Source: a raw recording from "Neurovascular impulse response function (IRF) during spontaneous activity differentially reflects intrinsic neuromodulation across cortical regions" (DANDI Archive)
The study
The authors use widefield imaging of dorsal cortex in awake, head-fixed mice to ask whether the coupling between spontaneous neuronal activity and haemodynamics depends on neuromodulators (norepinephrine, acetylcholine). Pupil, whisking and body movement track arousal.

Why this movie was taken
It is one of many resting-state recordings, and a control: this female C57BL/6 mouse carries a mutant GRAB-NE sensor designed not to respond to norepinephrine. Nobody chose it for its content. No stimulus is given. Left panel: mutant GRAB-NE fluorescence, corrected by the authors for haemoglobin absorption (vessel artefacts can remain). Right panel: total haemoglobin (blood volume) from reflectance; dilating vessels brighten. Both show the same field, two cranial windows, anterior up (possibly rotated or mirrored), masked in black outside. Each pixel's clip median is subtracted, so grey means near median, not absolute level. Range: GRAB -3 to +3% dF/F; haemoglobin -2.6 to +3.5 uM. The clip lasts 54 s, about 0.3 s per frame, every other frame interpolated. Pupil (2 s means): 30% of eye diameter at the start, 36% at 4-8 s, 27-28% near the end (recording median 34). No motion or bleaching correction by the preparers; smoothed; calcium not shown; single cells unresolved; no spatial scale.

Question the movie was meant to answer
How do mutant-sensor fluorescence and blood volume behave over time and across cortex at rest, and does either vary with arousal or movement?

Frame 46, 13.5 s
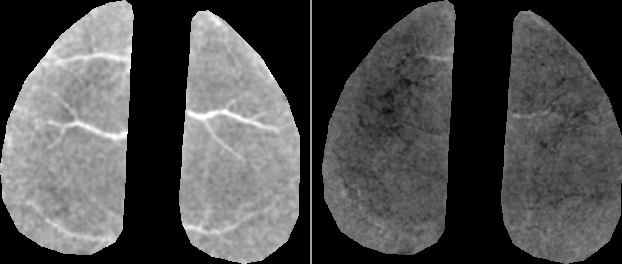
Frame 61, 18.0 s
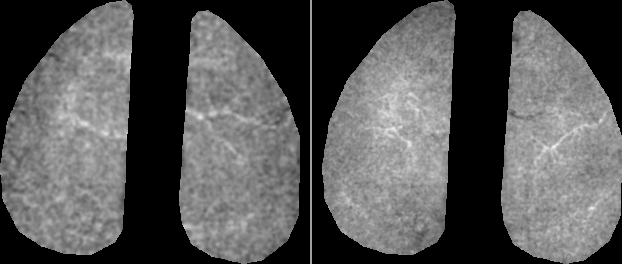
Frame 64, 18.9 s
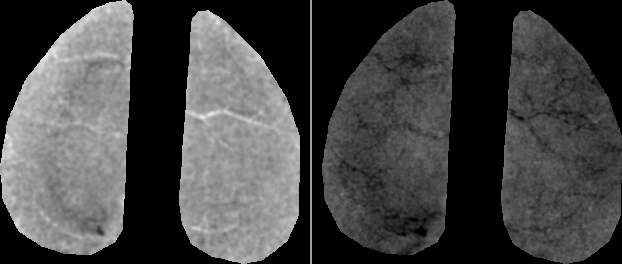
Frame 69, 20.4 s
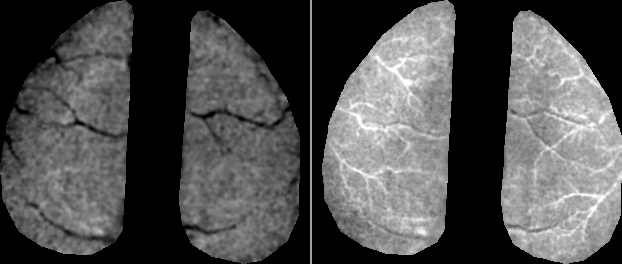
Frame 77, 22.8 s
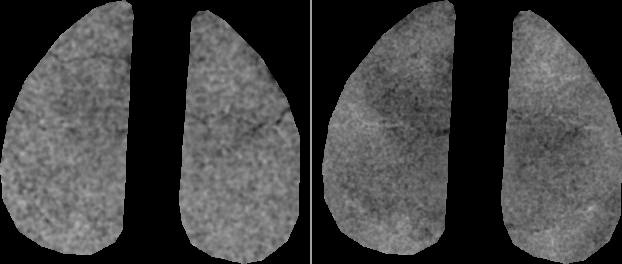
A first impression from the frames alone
Venous fluorescence reports the recent dilation of upstream tissue, not the vein's own blood volume, and its sign suggests overcorrection. Seen: the trunks are bright while blood-poor at 24.6 s, dark while blood-poor at 19.8 s, dark while relatively full at 49.2 s (best in one hemisphere) and 54.0 s, and bright while full at 52.2 s. From the notes' measurements: brightening follows tissue filling by 0.6-1.2 s (r about 0.6, against about 0.1 with venous blood volume), and the lag recurs in three other control recordings. Established: near 470 nm oxyhaemoglobin absorbs more than deoxyhaemoglobin, so if blue excitation was used (wavelength not given here), fresher venous blood left uncorrected should make veins dimmer, not brighter. Inference: brightening after dilation points to overcorrection of an oxygenation change, or an error in the venous oxy/deoxy estimate, rather than simple residual absorption. A non-responding sensor thus yields a delayed, tree-shaped signal that could pass for a slow neuromodulator response, or might serve as an accidental venous-oxygenation readout.

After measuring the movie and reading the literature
Control sensor veins flicker with blood filling changes
In mice carrying a sensor that should not respond to norepinephrine, the large draining veins still tend to dim as the brain fills with blood and brighten as it empties, which is most likely leftover blood contamination; these data cannot show that it measures past dilation, vein oxygen or overcorrection.

What the claim needs and cannot get comes first. Overcorrection requires raw fluorescence; venous oxygenation requires HbO and HbR; a 0.6-1.2 s delay requires 10 Hz data. None is in the movies, so the proposed mechanism is untested.

What is seen: pial veins of a mouse with a norepinephrine-blind GRAB mutant brighten and darken by about 1-2% dF/F at rest. Vein contrast has SD 0.81% against 0.06% for shifted masks, hemispheres agree (r 0.96), and the slope is one-signed across veins, arguing against motion. The named frames hold up in sign.

The first reader's lagged correlation is real (0.55) but is half of a biphasic relation: blood volume 0.6 s later correlates at -0.57. Minus the rate of filling fits better (r 0.72), survives masks defined on the other half of the clip, and vanishes against other movies. It exceeds chance in 4 of 4 mutant-control recordings from 3 mice (0.72, 0.50, 0.47, 0.75) and in 1 of 2 functional-sensor mice (0.34; the other 0.14, p 0.09). Against my reading: in rec_16137717 the delayed brightening is stronger than the advanced dimming (CI 0.05-0.43); both functional-sensor mice lack the advanced dimming; and in rec_16137719 two positive lags predict as well as the derivative. So a delayed component is not excluded, but its sign does not reveal overcorrection.

Independence from the vein's own blood is not shown: vein and tissue HbT correlate at 0.94, and in other recordings local vein HbT helps prediction. 'Upstream' is not identified either: in the main movie each vein follows both hemispheres equally.

Could processing have produced it? The signal exists only in corrected maps, so the haemoglobin correction may itself create it; that is the favoured class of explanation. Excerpting every sixth frame, without described temporal smoothing, could also create the apparent timing: simulated 1.2-3.2 Hz rhythms give one-sample lags of either sign, and blood-volume autocorrelation at one sample is only 0.26-0.42 in controls. Interpolated frames were excluded from the correlations; spatial smoothing and median subtraction cannot by themselves make a fluctuating vein-shaped signal (inference).

Where a red channel exists, red and green vein contrast agree at zero lag (0.83, 0.42), favouring a shared optical cause, though crosstalk or shared correction may contribute.

Nearest known paper opened: Ma 2016, which already warns of pathlength error and describes venous HbR washout; the group's correction uses spatially constant coefficients. New is only a measurement of the residual in these recordings. Practical use: mask veins before reading GRAB transients.

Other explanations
1. Overcorrected venous oxygenation lagging tissue filling (the reader's reading): about 25%. For: positive lag in 6 of 6 recordings; stronger than the lead in rec_16137717 and nominally in both functional-sensor movies; in rec_16137719 two positive lags (R2 0.13) match minus dHbT/dt (0.11); delayed venous HbR washout is established. Against: an equal or larger negative lead in the main movie and rec_16137723; lag equals one or two samples. Needed test, raw fluorescence with HbO and HbR, cannot be run. My inference: an over-long 625 nm path in veins would favour undercorrection.
2. Residual vein volume/pathlength error: about 25%, may coexist. For: local vein HbT has negative weight in 6 of 6 (-0.05 to -0.56); adding its lags raises R2 from 0.31 to 0.63 in rec_16137717 and 0.05 to 0.26 in rec_16137719. Against: adds nothing in the main movie (0.58 to 0.56), rec_16137723 or the functional-sensor movies.
3. Undersampled fast rhythm (breathing, pulse) and/or channel strobing offset as a major contributor to the apparent timing: about 30%. For: HbT autocorrelation at one sample 0.26-0.42 in controls, -0.12 in rec_16137793, where calcium-HbT correlation flips from 0.51 to -0.33 within 0.6 s; simulated 1.2-3.2 Hz bands with 0.1-0.3 s delays give strong one-sample correlations of either sign. Against: HbT maps show plausible vessel trees; a real 0.15-0.45 Hz rhythm delayed 0.6-0.9 s also fits. Undecided.
4. Brain motion: under 5%. One-signed profile; movement vs |vein F| r -0.00, signed r 0.32.
5. Norepinephrine/sensor response: under 3%.
6. Noise, saturation, interpolation: under 1% for the vein signal itself.

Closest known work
Nearest: PMC5003860 (Ma 2016; opened). Same: average pathlengths cause conversion errors where absorption is heterogeneous, small timing nuances need care, veins lose HbR with little HbT change, haemodynamic confounds of fluorescence show vessel structures. Different: no mutant neuromodulator sensor, and no rate-of-filling relation in veins in the passages read. Left as new: only the measured residual in 4 mutant-control recordings from 3 mice, with its timing unresolved.
PMC11177117 (opened): same system family and correction; GRAB-ACh, no vein residual in the passages read.
PMC12119086 (opened): activity-independent GFP shows about 1% dF/F changes attributed to vessel diameter and oxygenation, and widefield contamination is called well documented; different: uncorrected GFP, not a vein residual after spectral correction.
Scott 2018 and Valley 2020: seen only as citations in PMC12119086, not opened.

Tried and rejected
Motion (one-signed profile). Chance correlation (surrogates, mismatched movies, split-half masks). Mask circularity (split-half values 0.48-0.79 in the mutant controls). Hemisphere-specific coupling: left-right difference r at 0.6 s 0.42 in rec_16137723 and 0.30 in rec_16137717, but 0.12 or less (lags 0.6-1.2 s) in the main movie and rec_16137719 and 0.14 in rec_16137773. Behaviour: no relation with |vein F|. Pure delay model: the derivative predicts better than the single 0.6 s lag in 4 of 4 mutant controls, but not in the two functional-sensor mice (0.09 vs 0.07; 0.01 vs -0.08), and in rec_16137719 two lags do as well. All-vessel artefact: blood-rich vessels outside the mask show SD only 0.04-0.07%, but the mask was chosen by GRAB variance, so this is partly by construction. Aliasing neither proved nor excluded.

